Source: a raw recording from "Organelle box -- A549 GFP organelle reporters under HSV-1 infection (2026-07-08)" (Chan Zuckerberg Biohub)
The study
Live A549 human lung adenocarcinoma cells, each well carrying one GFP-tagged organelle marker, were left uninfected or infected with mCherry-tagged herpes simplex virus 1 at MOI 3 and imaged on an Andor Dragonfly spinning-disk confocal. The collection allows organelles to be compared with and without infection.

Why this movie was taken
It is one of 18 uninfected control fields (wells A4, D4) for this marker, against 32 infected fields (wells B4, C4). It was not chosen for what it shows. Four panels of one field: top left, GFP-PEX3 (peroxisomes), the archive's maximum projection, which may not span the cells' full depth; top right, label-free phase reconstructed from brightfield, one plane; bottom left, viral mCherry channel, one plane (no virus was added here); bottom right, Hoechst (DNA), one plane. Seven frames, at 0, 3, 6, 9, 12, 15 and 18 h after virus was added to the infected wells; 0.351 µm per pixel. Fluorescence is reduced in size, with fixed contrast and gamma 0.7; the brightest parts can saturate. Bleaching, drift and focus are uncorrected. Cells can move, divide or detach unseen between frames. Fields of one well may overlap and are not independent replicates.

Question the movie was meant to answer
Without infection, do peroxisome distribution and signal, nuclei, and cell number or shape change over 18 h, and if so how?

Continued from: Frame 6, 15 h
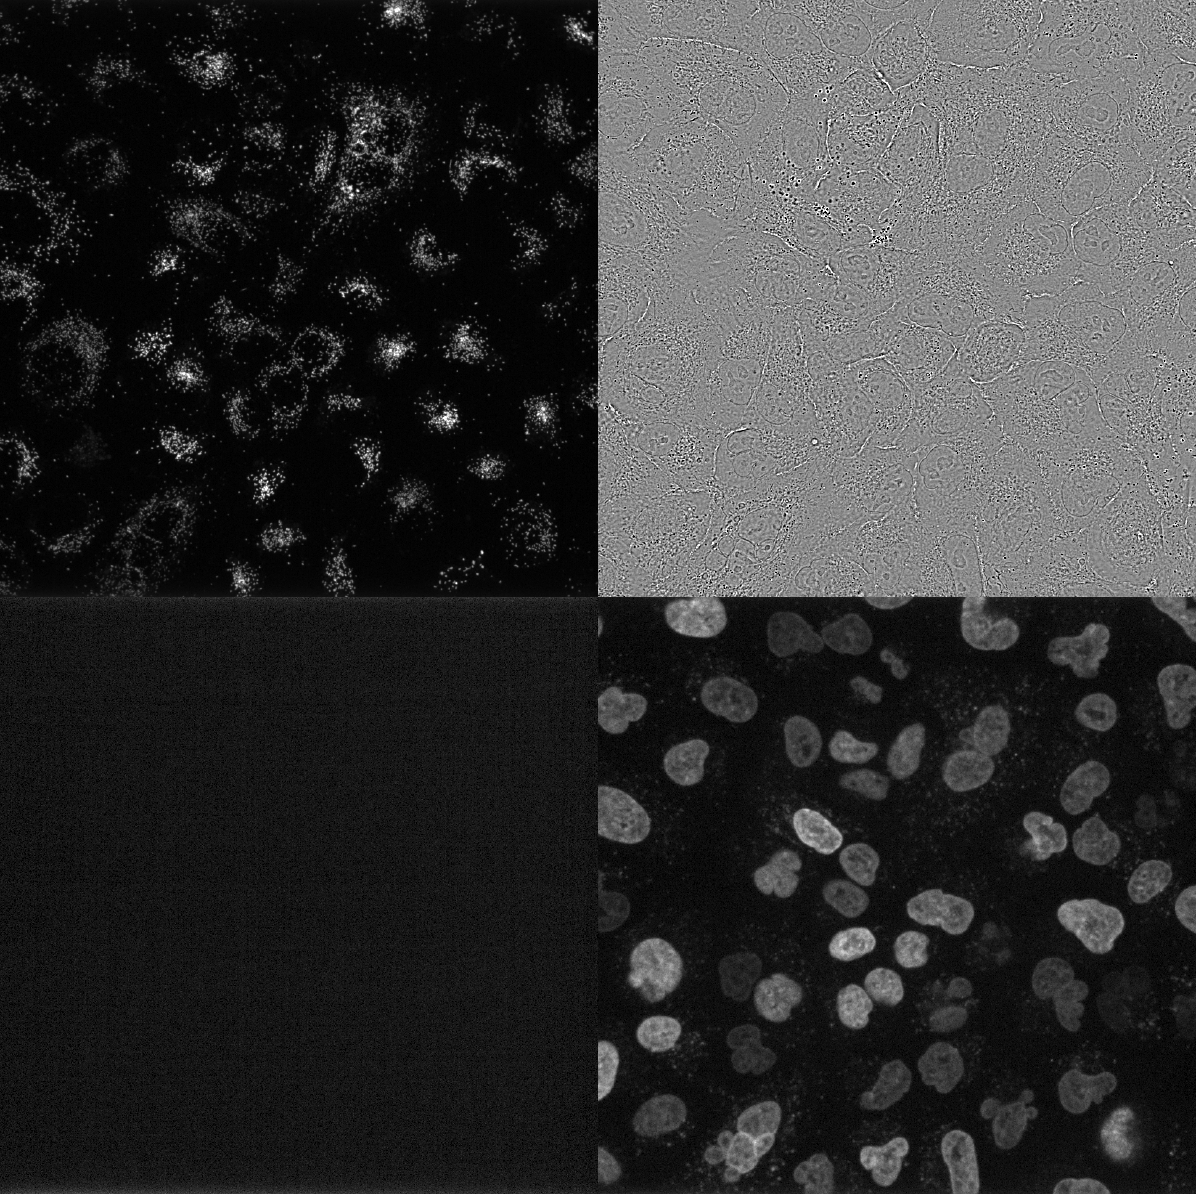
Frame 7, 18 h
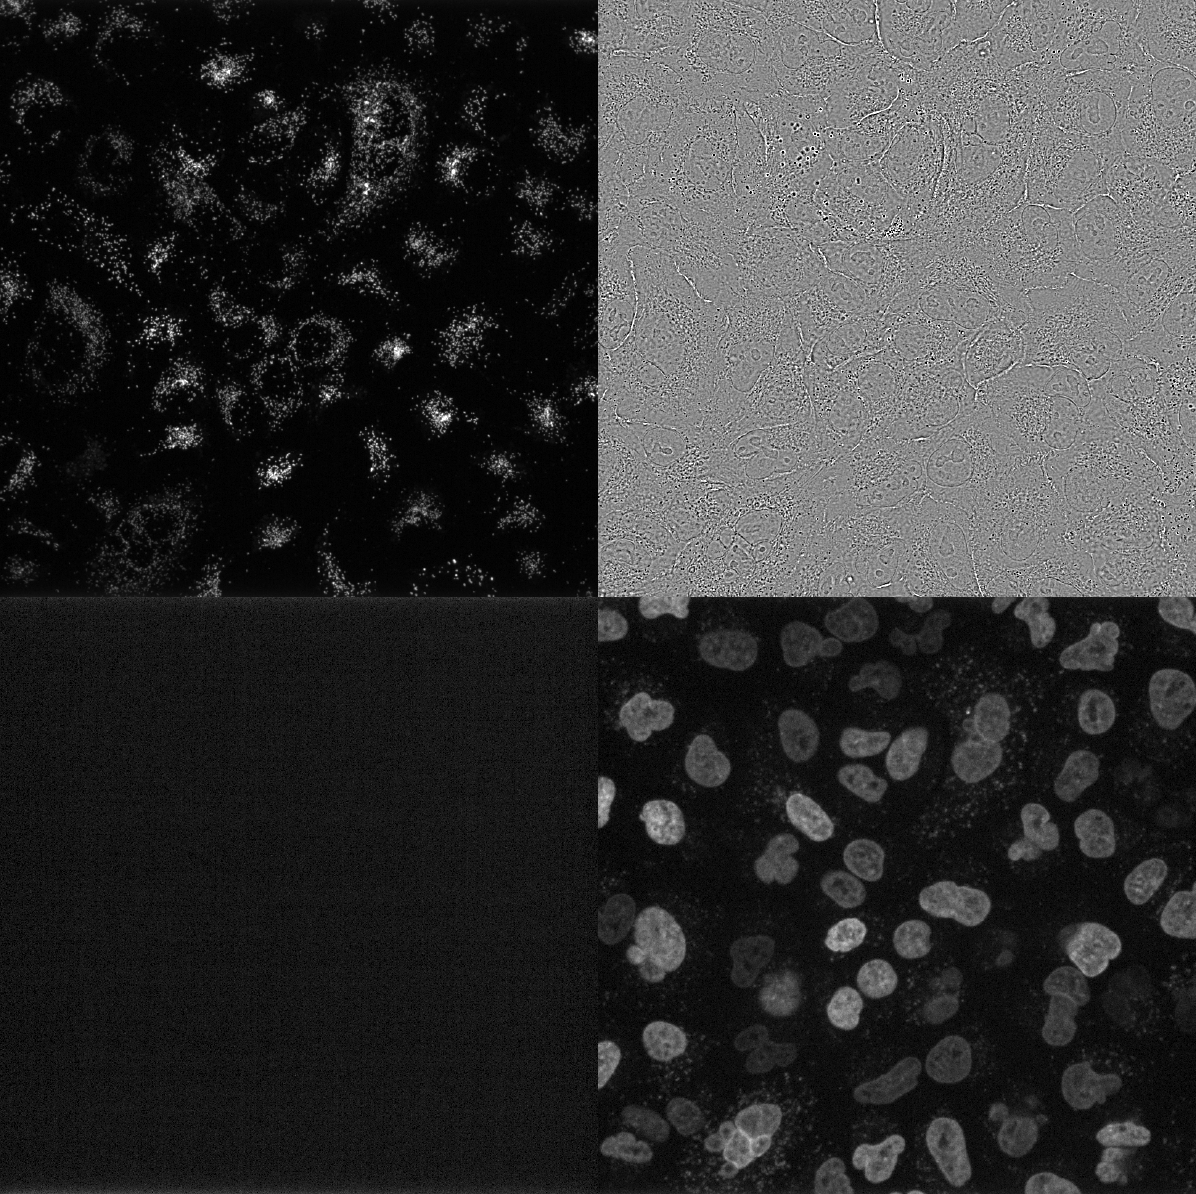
The uninfected layer is still dividing, and several divisions begun earlier are now resolved. The blurred edge nucleus of 15 h has become two small, closely stacked nuclei, and its broad disc of peroxisomes has split into two groups; this favours the mitotic-entry reading over simple defocus. Near the multinucleate cell, a nucleus of about 200 µm² has apparently given way to two dim ones of about 130 µm², and its GFP-PEX3 arc to two loose groups. At the same edge a large nucleus may also have been replaced by two smaller, bright ones, its wide arc now a loose string, but the field cuts this pair.

The small, irregular daughters near the top have larger, dimmer, still lobed nuclei as their chromatin decondenses. A compact peroxisome cluster has returned near one, while the other has only a sparse group nearby, so regathering varies between sisters. Another nucleus, below centre, is now rounded and blurred, possibly preparing to divide.

The binucleate cell keeps its broad array, hollowed around its nuclei again. Over 18 h without virus, nuclei and detectable peroxisomes both rose by about a quarter, while individual PEX3 puncta dimmed by about a third and the field's total by about 15%. Hoechst-stained nuclei dimmed too, so bleaching is a likely contributor. mCherry never rose.

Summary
These uninfected A549 cells kept their peroxisomes as separate GFP-PEX3 puncta, mostly gathered beside the nucleus, probably by transport along microtubules toward the organising centre. Extra PEX3 from the tag could add to this, since high Pex3 clusters peroxisomes in yeast and alters their morphology in flies (PMC12238565). Two cell states set the pattern. Interphase cells held tight clusters, crescents or rings and slowly shifted between them. Cells in or just out of division had looser, scattered puncta.

An anaphase cell at 0 h had become two neighbours with compact clusters by 3 h. The most divisions were caught at 9 h, when three cells were in late anaphase or telophase, two of them with clearly strung-out or partly gathered peroxisomes; by 12 h the daughters had perinuclear pools. Fresh divisions at 12, 15 and 18 h again showed dispersed or loosely grouped puncta. Regathering was usually complete by the next frame, so within 3 h, though one pair of sisters was still uneven at 18 h. Inherited peroxisomes probably supply each daughter's pool. The layer became more crowded, while a binucleate cell kept its broad array throughout.

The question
Yes. Distribution changed cell by cell: peroxisomes alternated between dispersal around division and perinuclear gathering (clearest at 0–3, 9–12 and 12–15 h), and some interphase crescents opened into rings. Signal changed modestly across the layer. Mean PEX3 fell about 15%, mostly between 3 and 9 h; individual puncta dimmed by about a third while detectable puncta rose by about a fifth, roughly in step with nuclei. Puncta also dimmed in other uninfected fields of both wells, where total PEX3 held or rose as cells multiplied. Bleaching, or PEX3 shared out at division, could explain this; focus is uncorrected. Nuclear Hoechst fell by nearly 40%, as in the other controls. Nuclei rose from roughly 55 to nearly 70, counting those cut by the edge, and many were lobed from the start. Cells rounded and blebbed in mitosis, then flattened. No definite death was seen. The answer is clear for distribution and division, but partial for true PEX3 amount and cell number, because cells can cross the field edge.

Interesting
1. Lobed nuclei and micronuclei are present at 0 h and arise again at later divisions. The apparent chromatin strand at 0 h suggests ongoing segregation errors. I am confident of the shapes, moderately of the cause. H2B imaging every few minutes, with centromere and lamin staining, would test it.

2. The binucleate cell, and a cell near the lower edge with clustered nuclei and micronuclei, did not visibly divide over 18 h while many neighbours did. A division at 12 h may have made another such cell: its two nuclei later touch and share one peroxisome cluster. In A549 cells, drug-induced cytokinesis failure can arrest the cycle through p53 and p21 (PMC5287111), but fibroblasts that failed cytokinesis without drug damage kept cycling (PMC554097). Confidence is low, with so few cells and a short window. Longer tracking, a membrane marker, EdU and p21 staining, and p53 knockdown would test it.

3. Small Hoechst-positive puncta outside the nucleus start around a few cells, notably the binucleate one, and spread through most of the layer, rising several-fold in density over 18 h while nuclei dim. They also increase in three other uninfected fields, but not in two infected ones. Dye slowly trapped in lysosomes or lamellar bodies would fit best; mitochondrial DNA or chromatin fragments remain possible. I am confident of the rise, unsure of their identity. LAMP1, TFAM and anti-DNA staining, DNase treatment of fixed cells, and neutralising acidic compartments would distinguish these.

